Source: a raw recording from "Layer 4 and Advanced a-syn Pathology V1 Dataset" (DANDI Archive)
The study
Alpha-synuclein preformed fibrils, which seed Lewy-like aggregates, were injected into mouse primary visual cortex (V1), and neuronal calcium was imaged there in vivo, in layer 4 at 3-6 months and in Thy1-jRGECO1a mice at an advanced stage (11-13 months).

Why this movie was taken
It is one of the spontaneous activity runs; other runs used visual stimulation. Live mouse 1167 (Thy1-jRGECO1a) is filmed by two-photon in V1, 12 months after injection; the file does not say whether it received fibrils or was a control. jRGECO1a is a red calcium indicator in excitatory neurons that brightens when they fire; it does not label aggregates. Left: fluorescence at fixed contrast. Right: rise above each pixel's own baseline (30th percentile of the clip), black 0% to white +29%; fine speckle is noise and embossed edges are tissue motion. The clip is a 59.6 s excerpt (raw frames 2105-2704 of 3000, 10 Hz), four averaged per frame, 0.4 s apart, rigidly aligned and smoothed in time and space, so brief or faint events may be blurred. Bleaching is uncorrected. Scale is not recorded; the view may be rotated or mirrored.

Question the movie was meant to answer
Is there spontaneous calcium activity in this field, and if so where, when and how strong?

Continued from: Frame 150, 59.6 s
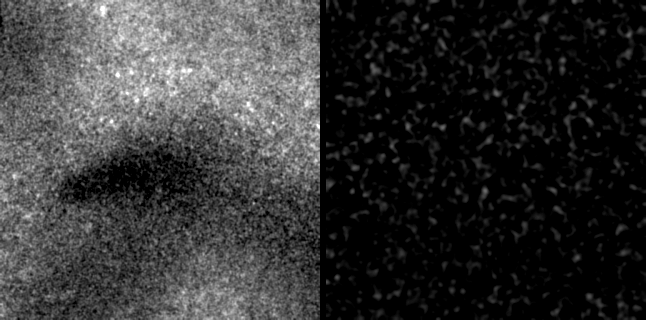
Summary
Excitatory neurons carry jRGECO1a, which brightens when firing or synaptic input admits calcium and dims as pumps and buffers clear it. Here the neuropil, a mesh of axons and dendrites, gives the readable signal; few cell bodies are recognisable. The neuropil probably joins in brief shared bouts. The clearest peak at 0.8, 4.4, 13.2, 15.6, 29.2, 42.8, 47.2 and 49.2 s. After the first, which fades over about two seconds, most rise and fall within about 0.8 s, the limit set by the blended sampling, so several may be bursts shorter than half a second. Smaller lifts of 2-4% recur between them, for example near 6.0, 9.2, 11.2, 17.6, 21.4, 26.8, 31.6, 33.2, 36.4 and 52.8 s. The margin beyond the probable vessel shadow and the neuropil on the shadow's far side usually rise most. The last seconds are quiet.

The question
The movie answers partly. Spontaneous calcium activity is probably present as field-wide neuropil bouts, modest in size: roughly 5-8% above the surrounding level on average, and 11-12% at 13.2 s in the margin and far side. The resting level falls by about 6% over the minute, probably from bleaching, so early bouts look too strong and late ones too weak; 49.2 s is nearly as strong as 13.2 s. The best evidence is at 12.8-14.0 and 14.8-16.4 s, when the signal rises and falls while the puncta keep their contrast, and at 47.2-47.6 s, when it drops without refocusing. Uneven rises, with puncta that do not brighten in proportion, argue against changing illumination. The bouts at 4.4, 29.2 and 42.8 s come with a shift in the tissue, so their size is less certain. Weak lifts at 26.8, 33.2, 36.4 and 52.8 s follow puncta sharpness and may be movement. No soma or dendrite gives a convincing transient, although cell-sized transients are obvious in another mouse of the dataset; single-neuron firing is unresolved, and no treatment effect can be inferred.

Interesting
1. The margin and far side respond together in most strong bouts, but the margin dominates at 4.4 s and the far side at 17.6 s. At 46.8 s both are further into their rise than the rest of the field. Different or spreading inputs could do this, but so could tilt through focus. Confidence is low to moderate. Test: faster volumetric imaging with a calcium-insensitive reference fluorophore.

2. Peaks often follow each other by about 2 s (9.2, 11.2, 13.2, 15.6, 17.6 s; 47.2, 49.2 s), without strict regularity. In other work V1 neuropil fluctuations are more coherent under light anaesthesia than in quiet wakefulness (PMC5519560), and this mouse's state is not given. Slow cortical rhythms, arousal or body movement are all possible; the cause is a guess. Test: analyse all 3000 frames alongside pupil, locomotion, breathing and local field potential.

3. The main puncta persist all minute and do not brighten in proportion to the bouts. They could be lysosomal jRGECO1a, which accumulates in these mouse lines (PMC6181368), or lipofuscin, rather than active boutons. Confidence is moderate that they are largely inactive, low on identity. Test: emission spectra, unlabelled littermates and LAMP1 staining, with phospho-synuclein staining for any link to aggregates.

